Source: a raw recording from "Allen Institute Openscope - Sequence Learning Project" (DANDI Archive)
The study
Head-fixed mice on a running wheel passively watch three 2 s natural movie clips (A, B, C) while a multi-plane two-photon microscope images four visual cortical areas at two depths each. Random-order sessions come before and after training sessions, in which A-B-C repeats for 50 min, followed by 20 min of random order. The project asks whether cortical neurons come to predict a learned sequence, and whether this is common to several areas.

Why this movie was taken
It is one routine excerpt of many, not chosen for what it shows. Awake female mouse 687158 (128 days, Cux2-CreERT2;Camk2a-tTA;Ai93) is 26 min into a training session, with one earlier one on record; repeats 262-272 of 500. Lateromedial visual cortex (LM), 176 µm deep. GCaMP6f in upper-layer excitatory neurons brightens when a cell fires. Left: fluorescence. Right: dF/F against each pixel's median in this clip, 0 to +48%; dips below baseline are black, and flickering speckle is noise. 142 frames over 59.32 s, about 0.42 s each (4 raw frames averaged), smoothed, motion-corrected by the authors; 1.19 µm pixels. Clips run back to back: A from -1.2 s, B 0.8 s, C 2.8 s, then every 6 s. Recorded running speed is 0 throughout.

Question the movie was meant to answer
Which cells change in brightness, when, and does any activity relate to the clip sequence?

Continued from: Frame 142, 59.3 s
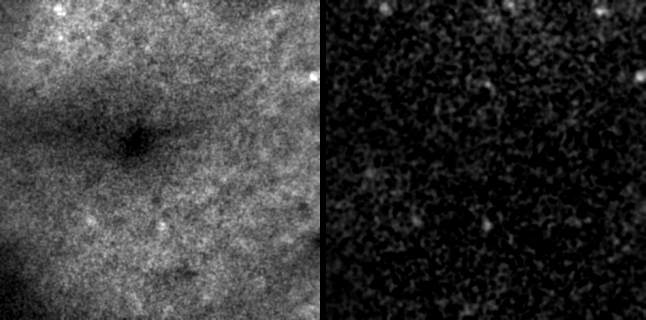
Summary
Upper-layer excitatory neurons in LM spike sparsely, and GCaMP6f reports each burst as a brightening that fades as calcium is cleared. Across about ten A-B-C passes cells took turns, most bright for a second or less, and many returned at the same point in the sequence. A mid-field neuron fired strongly around each C onset from 20.6 s: 20.6-21.0, 26.9, 32.8, 38.7, 44.6-45.0, 50.9 and 56.8 s. Earlier it was weak (2.5, 14.7 s) or absent. A lower-edge cell, a low side-edge cell and two high cells joined it on some passes. Late in C, or as A began, a high cell (22.3-22.7, 28.6, 46.7, 52.6, 58.9 s), a distant cell (22.7, 28.6, 40.8, 52.6, 58.9 s) and a side-edge cell (28.2, 40.4, 52.6, 58.5 s) recurred. A weak patch rose about 1 s into seven successive A clips from 17.7 s, and a small source rose in most B clips from 25.7 s. Other firing was irregular: a burst at 31.1 s did not return, the 35.8 s group returned only partly at 41.7 s, and a low-field neuron stayed raised from 33 to beyond 36 s.

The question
The movie shows which cells brighten and when, and some activity clearly relates to the clip sequence. Of 116 candidate active sites, 22 repeat with the 6 s sequence beyond a p = 0.01 shuffle threshold, where about one is expected by chance; other assumed periods gave at most three. As a caution, the same test flagged 4 of 74 sites in a random-order excerpt from this mouse. The mid-field neuron is best supported. At 44.6 s it saturated about 0.3 s before C, and at 20.6 s about 0.2 s before, so C is unlikely to start its burst; frames average 0.42 s. Late B drive and anticipation of C remain inseparable, because B always precedes C here. The same holds for late-C cells and A. Cells locked to A, B and C together tile the sequence, as ordinary responses to movie content would. Learning cannot be judged from one excerpt.

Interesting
1. The mid-field neuron was weak or absent near C in the first three passes, then strong in all seven others. The late-C cells, the A-locked patch and the tissue's overall brightness also rose from around 20 s. A shared change such as arousal, or slow focus drift, is therefore likelier than plasticity in one cell. Confidence is low. Traces over all 500 repeats, compared with pupil size and random-order blocks, would test this.

2. The low-field neuron held activity across C and A at 33-36 s, yet fired only briefly at 28.2, 40.4 and 58.1-58.5 s, always late in C. The sustained firing is fairly certain; internal state adding to a late-C preference is a guess. Deconvolved activity could be compared with pupil and face video.

3. Diffuse tissue-wide brightness also follows the sequence: about 2% high from the end of C through most of A, then about 2% low as A gives way to B, with similar patterns in both halves of the clip. The tissue shifts by less than half a micrometre and its fine structure barely changes, so clip-driven or arousal-linked neuropil activity is likelier than depth motion. Confidence is moderate; slight focus changes remain possible. Imaging a calcium-insensitive fluorophore simultaneously would separate the two.

